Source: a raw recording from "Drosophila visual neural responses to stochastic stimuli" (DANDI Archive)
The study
The authors change ion channel expression in single cell types of the fly's motion-detection circuit and ask how the timing of excitatory and inhibitory inputs relates to the speed tuning of the direction-selective cells T4 (light edges) and T5 (dark edges). Mi1 and Tm3 excite T4; Mi4 and the amacrine cell CT1 inhibit it.

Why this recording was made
It is one of many two-photon recordings of neurons in flies viewing visual stimuli. This is a female control with no manipulation listed (Mi1_GC6f); other flies in the set have NaChBac, slowpoke RNAi or slowpoke overexpression in Mi1. One greyscale panel shows Mi1 neurons in the optic lobe of a living fly with GCaMP6f, brighter as calcium rises. The clip covers 0 to 59.69 s in 195 frames, about 0.31 s apart, each averaging 4 raw frames, so faster changes are blurred. Times assume 13 Hz; a series header says 3 Hz, taken as an error. The excerpt is raw frames 9775-10554 of 11576, lightly smoothed, at fixed contrast, apparently already motion-corrected. Stimulus content and times, scale and orientation are not recorded. Stripes or uniform flicker are probably stray stimulus light.

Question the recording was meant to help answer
How does calcium in unmanipulated Mi1 neurons vary over time during visual stimulation?

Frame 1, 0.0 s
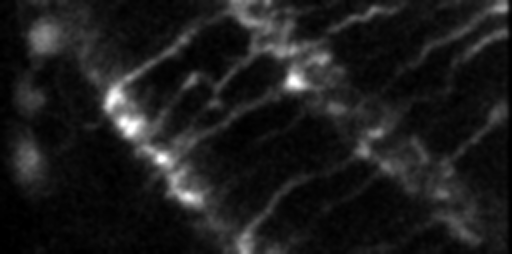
Mi1 neurons repeat once per column across the fly's medulla, each carrying brightness signals from one point in visual space inward. Known anatomy gives each cell a distal soma, arbors in layers M1 and M5, and a terminal in M9/10, where it excites T4. Photoreceptors release histamine onto lamina cells such as L1. Light reduces L1's inhibitory glutamate release, so Mi1 depolarizes to brightening, calcium enters through voltage-gated channels, and transmitter is released. Mi1's timing, together with that of Tm3, Mi4 and CT1, should shape T4's speed tuning, so this unmanipulated fly sets the baseline for channel-altered Mi1.

The Mi1 cells here show two arbor bands joined by thin parallel neurites, which continue past the second band. The rounded, dim bodies beyond the first band are probably somata, and a faint fibre runs toward them, so I read the bands as M1 then M5, with M10 outside the field; orientation is unrecorded, so this is provisional.

GCaMP6f is brightest in a few M1 swellings and one M5 spot, and weaker in neurites and somata. That could mean more calcium in those arbors, but also more indicator or better focus. One frame cannot separate these; changes over time within each arbor can.

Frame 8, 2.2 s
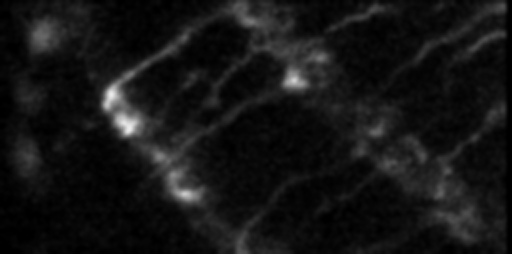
Calcium probably falls in several Mi1 cells together, most steeply in the cell with the middle M1 swelling. The arbors hold to 0.9 s; by 2.2 s that swelling, the short neurite with a swollen tip and the base of the thick neurite have each lost about half their fluorescence or more. The M5 spot loses about a third, and the bright M1 pair much less.

If drive to these columns was withdrawn, for example because their points in visual space darkened, L1 would release more glutamate, which inhibits Mi1 through the chloride channel GluClα (PMC6845231). Voltage-gated calcium entry would then fall and pumps would clear the remainder. The unequal loss suggests that neighbouring columns differ in drive or in resting calcium.

A slight focus shift is a weaker explanation. The short neurite fades but keeps its place and shape, and no arbor gains while the others lose. GCaMP6f is dim at low calcium, so a quieting cell's thin branches should sink toward invisibility. The far M5 arbor and a neurite past M5 barely change, so they probably belong to other cells.

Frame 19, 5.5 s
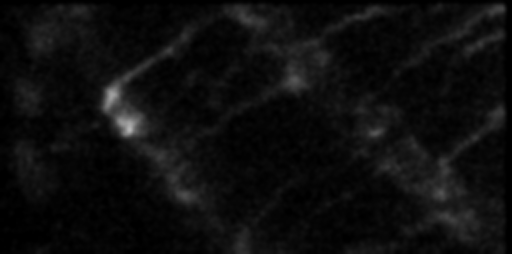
Mi1 calcium probably keeps sinking toward a low state in both arbor layers and in the somata. The M1 swelling beyond the middle one dims sharply between 2.2 and 2.8 s and reaches about a third of its starting level by 5.5 s. The bright M1 pair, which had held earlier, now loses close to half. All this makes a loss confined to one column unlikely.

The fall is slow: the middle swelling decays with a time constant near 1.3 s and the bright pair nearer 2.5 s, whereas GCaMP6f usually dims within a few hundred milliseconds once calcium entry stops. Drive may be withdrawn gradually, or a sustained calcium load may be slow to clear.

The neurites between M1 and M5 become very faint, yet each can still be found in the same place and at the same width, as expected of branches losing calcium rather than leaving the focal plane. Near 4.6 s a neurite past M5 and the far M5 arbor it meets brighten on their own, so another cell is probably being driven differently. The M5 spot recovers only briefly near 4.6 to 4.9 s.

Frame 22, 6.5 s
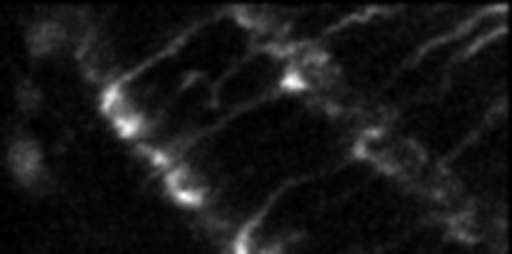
Mi1 calcium probably rises in many columns at once, so a shared excitatory drive has returned. After one more dim frame at 5.8 s, both M1 swellings, the M5 spot and the thick neurite's base climb by 6.2 s, and by 6.5 s the middle and far swellings and the M5 spot are three to five times brighter. The bright M1 pair gains less, from a higher starting level.

Brightening would reduce L1's glutamate release, lift the inhibition of Mi1 and open calcium channels. The rise takes under a second and the preceding fall took several, as expected if entry is quick and removal slow.

The short neurite with the swollen tip and the somata also become visible again. That does not require movement, because GCaMP6f in a quiet branch is nearly dark and calcium would reveal it. These branches return with the same width and position, and nothing in the field clearly dims as they appear. The neurite past M5 that brightened at 4.6 s had already faded before this rise and stays low, consistent with a separate cell.

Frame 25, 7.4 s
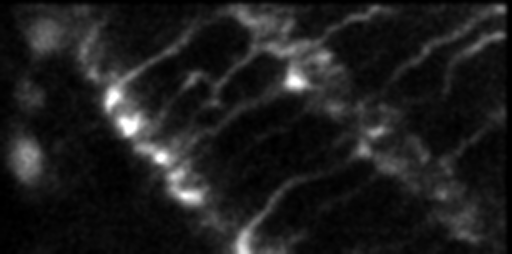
Mi1 calcium reaches a sustained high level in both arbor layers. The M1 swellings and M5 spot gain most by 7.1 s and then level off, whereas two of the somata are still climbing at 7.4 s. Slower, later somatic rises are expected when calcium enters at the arbors and reaches the cell body through a thin fibre; a change of focus would show arbors and somata at the same moment.

The thin neurites between M1 and M5 brighten later than the arbors as well. Their emergence therefore fits calcium filling whole cells from a dim resting state. A small movement could add to this, but no group of branches is exchanged for another.

With more signal, the anatomy is clearer and corrects my earlier "short neurite with a swollen tip": it extends toward M1 and nearly meets the kinked branch from M5, so it is probably the middle of one Mi1 neurite. It brightens and dims with the middle M1 swelling, so the two probably belong to one cell whose M1 depolarization is carried to M5.

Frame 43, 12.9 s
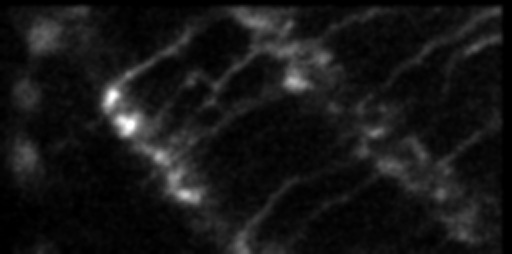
Mi1 calcium stays high for about five seconds and then begins to fall across columns. From 7.4 to 11.1 s the M1 swellings and M5 spot form a nearly flat plateau. In other flies, Mi1 answers a five-second flash with an initial peak that settles to a lower plateau within 2 s (PMC6845231). No such peak stands out here, so the drive may be a continuing fluctuation rather than one step, although averaging and clipping in the brightest swellings could hide a peak.

The fall starts at 11.4 s in the M5 spot, the somata and the faint far end of M1. The middle M1 swelling holds until 12.0 s and loses over a third by 12.9 s, while the bright pair loses little. Drive has probably been withdrawn from all these cells, with calcium clearing at different rates.

The thin neurites fade without changing place, and no other branch gains, so a tilt of the tissue is not needed. The crossing neurite stays nearly joined to its kinked partner throughout, supporting one continuous M1-to-M5 process.

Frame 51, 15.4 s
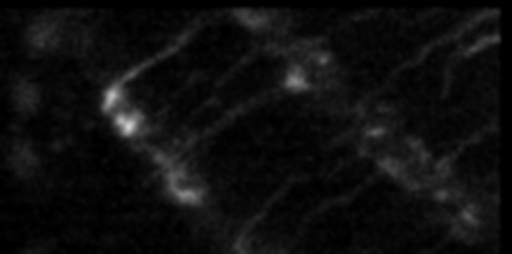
Most Mi1 cells continue to lose calcium, but one cell briefly regains it. The crossing neurite, the middle M1 swelling and the somata sink together to a low level by 15.4 s, while remaining in place and unchanged in width, so they are better read as quiet than as out of focus.

Against this fall, the far M1 swelling and the M5 spot reach a low at 14.2 s, jump at 14.5 s, peak at 14.8 s and fade again by 15.4 s. The bright M1 pair flickers up only slightly. The thin neurite between spot and swelling brightens with them, as it should if a single Mi1 cell depolarizes and calcium enters along its length.

A brief brightening in that cell's small patch of visual space could produce the transient, and so could activity arising within the circuit; without stimulus times the two cannot be separated. Because the change is confined to one cell's two arbors and their link, refocusing of the tissue would be an unlikely coincidence.

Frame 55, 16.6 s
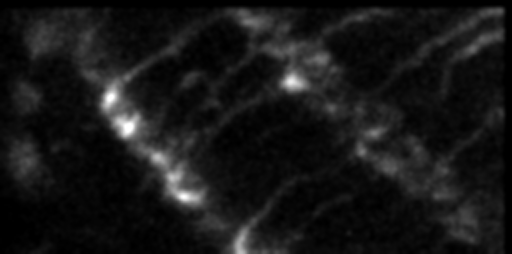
Mi1 calcium rises again in many columns over about half a second. The M5 spot dips at 15.7 s, then it, the M1 swellings and the bright M1 pair climb together, mostly from 16.0 to 16.6 s. The somata, the crossing neurite and a stretch of M1 beyond the pair begin to follow.

The pair reaches its half-rise near 16.4 s, ten seconds after the equivalent point at 6.4 s, and both rises follow several seconds of slow decline. Two instances cannot establish a rhythm, but a repeated visual stimulus that depolarizes all these columns would do this: L1's inhibition lifts, Mi1 depolarizes and calcium channels open.

The branches that come into view occupy the same places as before, so calcium lighting up dim processes explains them without the brain changing depth. The shared rise does not cancel the 14.8 s transient: the far M1 swelling and M5 spot brightened then almost alone, whereas now they rise with their neighbours.

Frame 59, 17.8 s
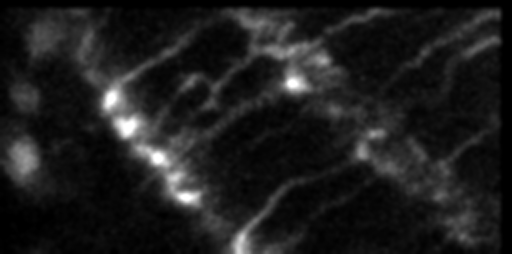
Calcium spreads through the rest of each Mi1 cell while the M1 arbors settle on their plateau. The far M1 swelling and M5 spot had nearly reached their level by 16.6 s and barely change; the bright M1 pair gains a little more. The thin neurites and somata catch up next, reaching half of their rise near 17.0 s against about 16.4 s in the arbors.

This order suits calcium entering mainly at the arbors and appearing later in the slender neurite and the cell body. The soma farthest along the row brightens several-fold, largely by 17.2 s. It can change so much because it is nearly dark at rest, and its time course resembles that of the thick neurite, which can now be followed to an M5 knot; they may be parts of one cell.

The crossing neurite meets its kinked partner again as it brightens. A neurite past M5 flickers on a different schedule, which suggests another cell rather than a tilt. The shared calcium rise proposed at 16.6 s therefore stands.

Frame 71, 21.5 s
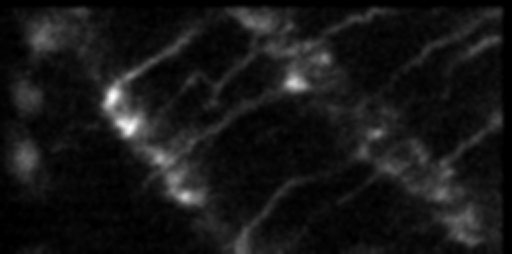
Mi1 calcium begins to fall across columns about five seconds after the last shared rise, as it did after 11.4 s. The middle M1 swelling weakens to 20.9 s and drops clearly by 21.5 s. The far M1 swelling, M5 spot, thick neurite and farthest soma fall with it, while the bright M1 pair again loses little at first. Withdrawal of drive to these columns would close calcium channels, and cells with more calcium or slower clearance would dim later.

The far M5 arbor does the opposite, brightening at 21.5 s together with a neurite past M5 that joins it. The fading cells do not change shape, so this is probably a separate Mi1 cell driven as the others are released, rather than a tilt.

The neurite from the M5 spot can now be followed into M1, with a faint fibre continuing on the soma side, fitting an Mi1 axon and cell-body fibre. It enters M1 between the middle and far swellings; the transient shared by spot and far swelling at 14.8 s makes those two the likelier pair.

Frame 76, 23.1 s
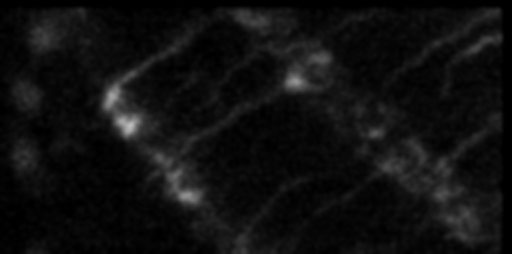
The Mi1 cell linking the far M1 swelling to the M5 spot shows a brief calcium rise while calcium falls in its neighbours. Swelling and spot dip at 21.8 s, brighten through 22.2 and 22.5 s and fade by 23.1 s, whereas the bright M1 pair only declines. A short depolarization of that one cell would admit calcium in both arbors, and pumps would then clear it. The neurite running from the M5 spot to M1 flickers up modestly with them and keeps its place. This repeats the 14.8 s event at a similar stage of the decline.

The bright pair, which held at first, now weakens along with the somata, the crossing neurite and the thick neurite. The other cells are therefore continuing the shared loss of drive that began near 21 s. They dim without losing their outlines, so a change in depth is not needed.

The far M5 arbor and its neurite past M5 were brightest near 21.5 to 21.8 s and fade by 23.1 s, so this separate cell has had a transient of its own.

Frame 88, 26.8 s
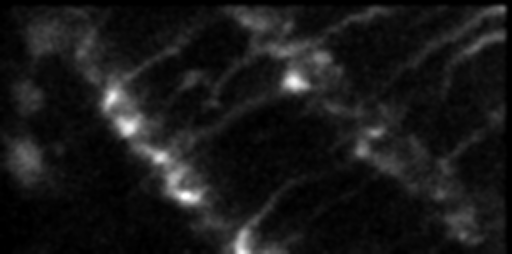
Mi1 calcium rises abruptly in many columns for the third time, ten seconds after the last. The M1 swellings, M5 spot and neurites sink until about 25.5 s, change little to 26.2 s, then most jump by 26.8 s. The bright M1 pair reaches its half-rise near 26.4 s, against 6.4 and 16.4 s before.

Such equal spacing points to an external clock, most simply a repeated visual stimulus that lifts L1's inhibition from all these columns and lets Mi1 depolarize. Slow build-up and release of muscle tension would hardly keep time this well.

The anatomy supports calcium too. The bright pair, the crossing neurite, its kinked partner, the somata and the M1 stretch beyond the pair return in the same places and widths as in the earlier bright periods, so the focal plane has not visibly moved. The arbors again lead, with the thin neurites and somata a few tenths of a second behind. The far M5 arbor gains little, as expected if it belongs to cells with a different drive. Movement evoked by the stimulus could still add a small part.

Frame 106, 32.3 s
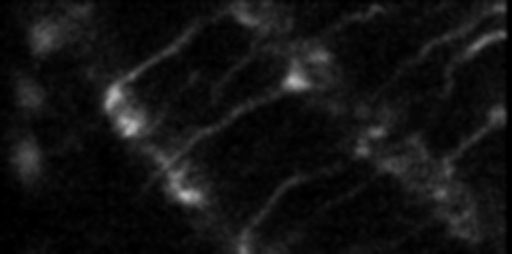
Mi1 calcium falls in both arbor layers about five seconds after the shared rise, as drive to these columns is probably withdrawn again. The bright M1 pair, M5 spot and thick neurite are still high at 31.1 s and begin to drop at 31.4 s. By 32.3 s the middle M1 swelling has lost most of its signal; the pair and the far swelling each lose about a third. The linking neurites stay sharp as the arbors dim, which is what falling calcium predicts.

The earlier falls began near 11.4 and 21.2 s. Rises and falls therefore alternate about every five seconds, a pattern that suits stimulus epochs separated by rest better than spontaneous muscle activity.

The brain does move somewhat here: the field shifts sideways between about 29 and 32 s. The middle swelling and the thick neurite's base dip near 30 s and recover, so movement may explain that part.

As the main arbors drop, the hooked neurite past M5 brightens. That again suggests a separate cell with its own timing.

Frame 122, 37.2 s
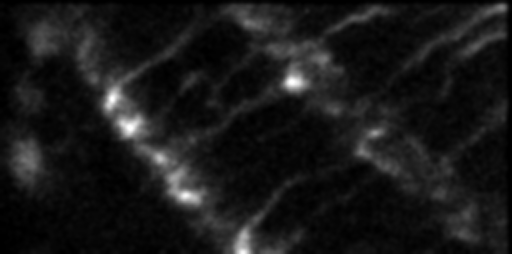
Mi1 calcium surges across columns for the fourth time, and the bright M1 pair's half-rise near 36.5 s again comes ten seconds after the last (6.4, 16.4, 26.4 s). A repeating stimulus is the simplest explanation. Movement evoked by such a stimulus could keep the same time, but the returning branches have unchanged positions and widths, so it would be a minor contributor.

The M1 swellings and M5 spot sink until about 35 s. At 35.4 to 35.7 s the far M1 swelling and M5 spot rise while the bright pair is still fading, then fall back by 36.0 s. The neurite joining them brightens as well, which is what calcium entry along one Mi1 cell would do, and matches the transients at 14.8 and 22.5 s.

The shared surge then begins in the pair, and the far swelling and M5 spot reach their half-rise about half a second later. Neighbouring columns are thus not driven identically, as would follow if each samples its own point of a changing scene. The crossing neurite, middle swelling and somata brighten last, to lower peaks than before.

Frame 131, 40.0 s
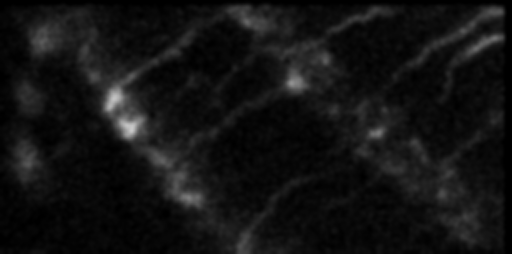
Mi1 columns part company: several lose calcium soon after the peak while the bright M1 pair keeps most of its signal. The M1 swellings, M5 spot and thick neurite peak at 37.5 to 37.8 s. By 38.8 s the middle and far swellings have lost over a third, and the base of the thick neurite more than half. At 40.0 s the middle and far swellings stand near 40% of their peak and the M5 spot near half, but the pair retains about three quarters.

Reduced drive to some columns, closing their calcium channels while the pair's column remains depolarized, would explain this. A patterned or randomly varying stimulus could do so, since each Mi1 sees only a small patch; faster adaptation in some cells is another possibility. The farthest soma declines more gradually than the thick neurite, in keeping with slower somatic calcium.

All the fading branches keep their place and shape, so a depth drift is not required. Since the pair is still high, this early fall does not overturn the alternation of about five seconds noted at 32.3 s.

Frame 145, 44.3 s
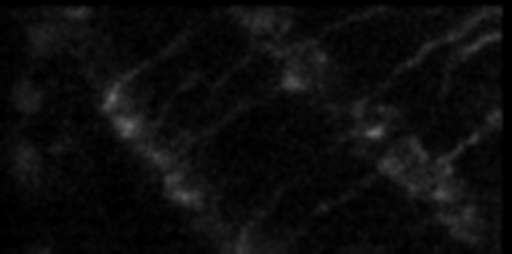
The bright M1 pair now loses its calcium, about five seconds after it rose, and the Mi1 cells return to a low state. The pair is fairly steady to 40.6 s, brightens briefly at 40.9 s, then falls fastest to 41.8 s and is weak by 44.3 s. The somata fade with it, while the other arbors were already low. Withdrawal of the shared drive fits well, because the fall comes ten seconds after the one near 31.4 s and restores the five-second alternation.

The pair looks less crisp at 44.3 s because its signal is faint. Its neurite, the crossing neurite and the thick neurite can all still be found at their usual positions and widths, so defocus is not needed. The far M5 arbor is more conspicuous against its dimmed neighbours, though it hardly brightens itself.

The far M1 swelling and M5 spot, with the middle swelling, flicker up together at 43.7 s and fall by 44.3 s, while the pair changes much less. A small, brief depolarization of these cells could do this; the far M5 arbor does not move in opposition.

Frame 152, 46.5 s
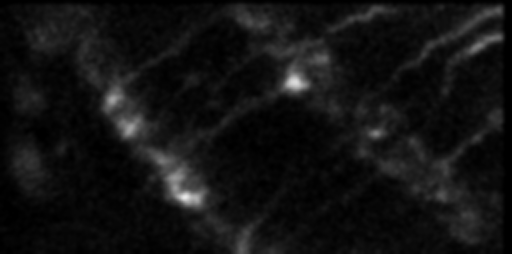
Mi1 calcium rises in two steps, first in one cell and then across many. The far M1 swelling and M5 spot brighten together at 45.2 s, are already fading at 45.5 s and are low by 45.8 s, while the bright M1 pair stays dim throughout. One Mi1 cell has probably depolarized briefly, letting calcium into its arbors in both layers, as near 14.8, 22.5 and 35.5 s.

The second step is shared. Swelling, spot and pair all begin to rise by 46.2 s and are clearly brighter at 46.5 s. The pair's half-rise near 46.4 s is again ten seconds after the last, so the same timed drive has probably returned, lifting L1's inhibition from several columns at once. The M1 stretch beyond the pair lights up with it.

The thick neurite's base has only started to brighten and the somata are still low, in line with the later rise of neurites and cell bodies in earlier surges. The hooked neurite and the far M5 arbor show no matching loss, so the surge is not explained by one set of branches leaving focus as another enters.

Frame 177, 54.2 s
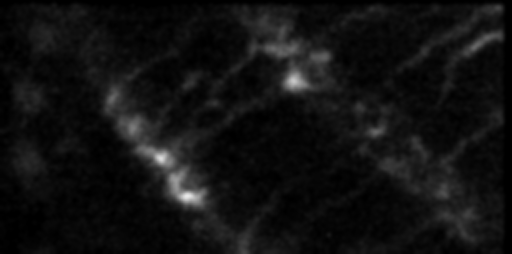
Mi1 columns follow different courses here, and calcium in the cell linking the far M1 swelling to the M5 spot often departs from that in the bright M1 pair. After the shared surge, swelling and spot dim sharply by 47.7 s while the pair holds near its plateau. The thick neurite and farthest soma are high at the same time, the soma peaking slightly later, as in earlier surges.

The pair stays up until 51.1 s and then loses about half its signal by 52.0 s. This is about five seconds after its rise and ten after its previous fall, so the shared drive has probably ended. The arbors and somata are low by 52.6 s.

Calcium then rises outside that cycle: the far swelling, M5 spot and middle swelling surge between 53.5 and 53.8 s and are still high at 54.2 s, with the pair flat. The crossing neurite and an M5 patch beside the spot brighten along with the middle swelling, consistent with a second cell being recruited. Local drive to two neighbouring columns, or activity arising within the circuit, could do this.

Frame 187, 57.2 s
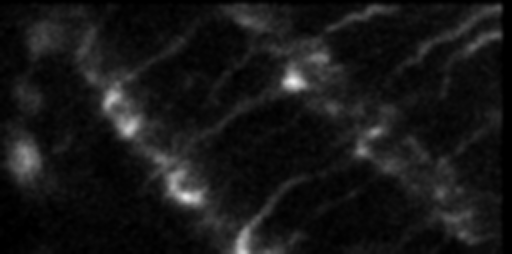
Mi1 calcium hands over from one set of cells to another. The middle M1 swelling and its crossing neurite, active at 54.2 s, fade from about 55.4 s and are low by 56.0 to 57.2 s. The far M1 swelling and M5 spot drop at 55.7 s, are lowest at 56.0 s and recover by 56.6 s. That brief loss and return of drive affects both arbors of one cell.

The bright M1 pair climbs from 55.7 s, most strongly after 56.3 s, with its half-rise near 56.5 s, ten seconds after that at 46.4 s. The shared, timed drive therefore appears again, and the 54 s rise is an extra event outside it.

The thick neurite's base jumps between 56.0 and 56.6 s and the farthest soma between 56.3 and 56.9 s. Calcium appearing first at the M1 base and then in the soma fits one cell filling from its arbor, and the neurite can be followed to an M5 knot. The middle swelling's fade is not a loss of focus, since the crossing neurite keeps its position and width; that cell simply gains little from this surge.

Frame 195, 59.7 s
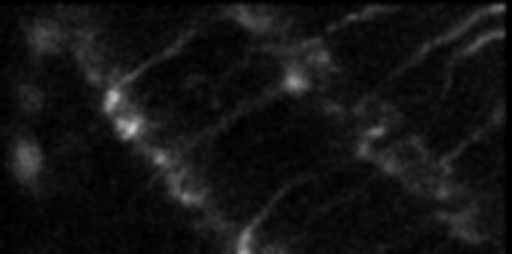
Calcium probably falls in the Mi1 cell linking the far M1 swelling to the M5 spot while its neighbours stay active. Swelling and spot are strong through 57.8 s, weaken to 58.8 s and are low at 59.4 and 59.7 s, and the neurite between them stays traceable. The bright M1 pair peaks at 58.5 s. Falling excitatory drive to one column would close calcium channels in both its arbors and spare the others.

A dip near 59.4 s is shared by the pair, the thick neurite's base and the somata, and even the gaps between cells darken, so part of it is probably movement or a change in detected light. The pair and the thick neurite largely recover by 59.7 s; the far swelling and M5 spot do not, which is why a calcium fall remains likely for that cell.

The shared plateau that began near 56.5 s is not over when the recording ends. Column-specific calcium in this control fly, as at 47.7 and 54 s, is thus layered on the ten-second surges. Stimulus times are still needed to say what drove either.

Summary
Mi1 neurons carry brightness signals column by column from M1 through M5 towards T4. In known physiology, light reduces L1's inhibitory glutamate release, so Mi1 depolarizes and calcium enters its arbors. Here GCaMP6f was brightest in M1 swellings and an M5 spot; layer names remain provisional.

Many Mi1 cells switched between a high and a low calcium state. The bright M1 pair rose near 6.4, 16.4, 26.4, 36.5, 46.4 and 56.5 s, 10.0 s apart to within about 0.1 s, and each completed high state lasted about five seconds. The first high plateaus were flat and the falls took one to several seconds. Neurites and somata rose more slowly than arbors. Branches that seemed to vanish only dimmed: they kept their place and width, and no structure became consistently darker in the high state, so depth drift is not the main cause. Single cells also departed from the shared pattern. The far M1 swelling, its neurite and the M5 spot behaved as one cell, with transients near 14.8, 22.5, 35.5, 45.2 and 54 s. The middle M1 swelling and crossing neurite formed another. From 37.8 s columns diverged.

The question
The movie answers this largely. Calcium in control Mi1 neurons varies on two patterns: a shared alternation of about five seconds high and five low, and briefer changes confined to one or two cells. In the shared pattern the bright pair changes about twofold, and the middle swelling, thick neurite and farthest soma three- to fivefold in the first four cycles. The regular timing makes a repeated visual stimulus the likeliest cause, and another control fly and two channel-altered flies of the set also vary on a ten-second cycle, though one further control does not. Stimulus content and times are unrecorded, so the movie gives no response latency or tuning. Averaging to 0.31 s blurs the fast kinetics that matter for T4's speed tuning, and clipping hides part of the bright pair's early peaks.

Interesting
First, the shared alternation keeps time with an external clock. I am confident of the spacing and fairly confident that calcium, not movement, carries it. In other work a five-second flash gives Mi1 a peak that settles within 2 s (PMC6845231); no such peak stands out here, so a continuing, fluctuating stimulus is my guess. Stimulus logs, a darkness control and a calcium-independent red marker would test it.

Second, the far M1 swelling and M5 spot rise and fall together, sometimes while the bright pair is falling or flat. Depolarization probably spreads through one Mi1 cell while neighbouring columns receive different drive. My confidence is fairly high that they are one cell, and moderate about the cause; sparse labelling and local light spots would test it.

Third, cells changed differently over the minute. The bright pair dimmed in both states but kept its roughly twofold change, as bleaching of the indicator could produce. The middle swelling kept its low level, but its shared response shrank from more than fourfold to about 1.3-fold, although it rose strongly near 54 s. Adaptation or a changed stimulus in that column is possible; my confidence is low. Repeated identical stimuli with ratiometric imaging would test it.

